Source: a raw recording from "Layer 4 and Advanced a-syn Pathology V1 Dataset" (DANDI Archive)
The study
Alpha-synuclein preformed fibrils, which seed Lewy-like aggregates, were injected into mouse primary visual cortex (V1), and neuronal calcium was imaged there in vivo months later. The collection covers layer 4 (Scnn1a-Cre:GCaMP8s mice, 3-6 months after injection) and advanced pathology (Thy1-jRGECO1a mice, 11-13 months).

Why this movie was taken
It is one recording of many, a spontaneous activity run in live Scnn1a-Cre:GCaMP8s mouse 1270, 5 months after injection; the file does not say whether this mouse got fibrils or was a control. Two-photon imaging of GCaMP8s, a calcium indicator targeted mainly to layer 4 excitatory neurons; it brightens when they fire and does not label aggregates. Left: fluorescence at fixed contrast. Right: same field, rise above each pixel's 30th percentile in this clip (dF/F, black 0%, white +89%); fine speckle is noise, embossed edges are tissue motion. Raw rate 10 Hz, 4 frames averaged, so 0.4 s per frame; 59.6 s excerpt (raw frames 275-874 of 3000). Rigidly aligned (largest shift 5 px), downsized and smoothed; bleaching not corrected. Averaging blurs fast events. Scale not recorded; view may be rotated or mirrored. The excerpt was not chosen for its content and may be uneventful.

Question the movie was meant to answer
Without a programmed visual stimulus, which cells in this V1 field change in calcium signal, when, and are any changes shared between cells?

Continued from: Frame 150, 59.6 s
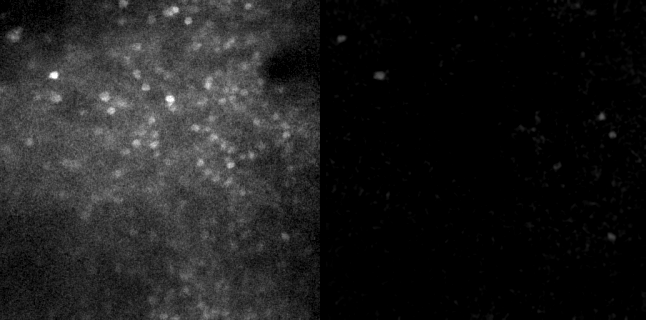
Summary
Layer 4 excitatory neurons combine thalamic input with local recurrence. When they spike, calcium enters and GCaMP8s brightens, then dims as calcium is cleared. Throughout the minute, activity passed between successive, partly overlapping sets of neurons, most lasting several seconds to about ten, over a fluctuating diffuse signal, probably neuropil and out-of-focus cells. The first set filled 0-11 s; four separated members overlapped at 4.8-6.0 s. About twenty somata, only three of them from that set, were raised over 13.6-21 s, and most let go between 21 and 24 s. An edge trio and a gap-side neuron rose together at 26.4 s. A corner pair was active at 28-34 s, and from 31.6 to 36 s part of the first set returned. A set of seventeen, many toward opposite margins, followed at 39-42 s, and one concentrated on the vessel-like gap's side, including a cluster trio, at 47-51 s. Diffuse signal dropped repeatedly, including at 19.2, 35.2 and 48.0 s, often while selected somata stayed bright. Somatic activity was sparsest at 55-59 s, and diffuse signal rebounded at 59.2 s.

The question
The movie answers partly. It shows clearly that individual neurons change and roughly when. Somatic sharing is real but partial: about 10% of pairs were strongly correlated (r above 0.6), against about 4% when the traces were shifted at random in time. Sharing took the form of changing subsets; no field-wide somatic burst appeared. The central pair diverged at 10.4-12.0 s. Every soma remained visible throughout, and inactive structure did not follow the sets, so a change of focal plane is an unlikely main cause. Diffuse changes were almost field-wide. They continued when the tissue was laterally still, but the raw signal of the vessel-like gap moved with them, so illumination, scattered light or depth may contribute. A steady decline of about 15% over the minute deepens the final low. Averaging over 0.4 s hides spike order, and cells active for long periods may have raised baselines, understating their dF/F. No treatment effect can be inferred.

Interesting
1. Activity moves through multi-second co-active sets, and part of the first set recurs at 31.6-36 s: seven of twelve active cells belonged to it, where about three are expected by chance. Similar succession appeared in another run of this mouse and in another mouse, and stable ensembles are known from spontaneous layer 2/3 activity in mouse visual cortex [PMC8376248]. Confidence is moderate to high for the sets, moderate for the recurrence and low for the cause: shared input, recurrence or behavioural state, since the tissue also shifted during both periods. Test with all 3000 raw frames against time-shuffled data, with pupil and running measurements, then single-cell photostimulation.

2. Selected somata stay bright while diffuse signal drops (19.2, 35.2, 48.0 s). Local firing may outlast a drop in common thalamic or state-related drive. Confidence is moderate for the dissociation, but low for this source. Test with thalamic axon imaging, an activity-independent reference dye and volumetric imaging to exclude optical and depth changes.

3. Some elevations last many seconds, as in the distant neuron. Indicator decay alone is unlikely to explain them, since the GCaMP8s signal halved in about 0.2 s in fly neurons [PMC10060165]. They could mean recurring spikes or slow calcium handling. Confidence is high that signals persist, but low about the mechanism. In other work, fibril-seeded mice showed more spontaneous activity in layer 2/3 of somatosensory cortex [PMC8643497], so this is worth comparing. Test with faster imaging and simultaneous cell-attached recording, then compare fibril and control mice with aggregate labelling.

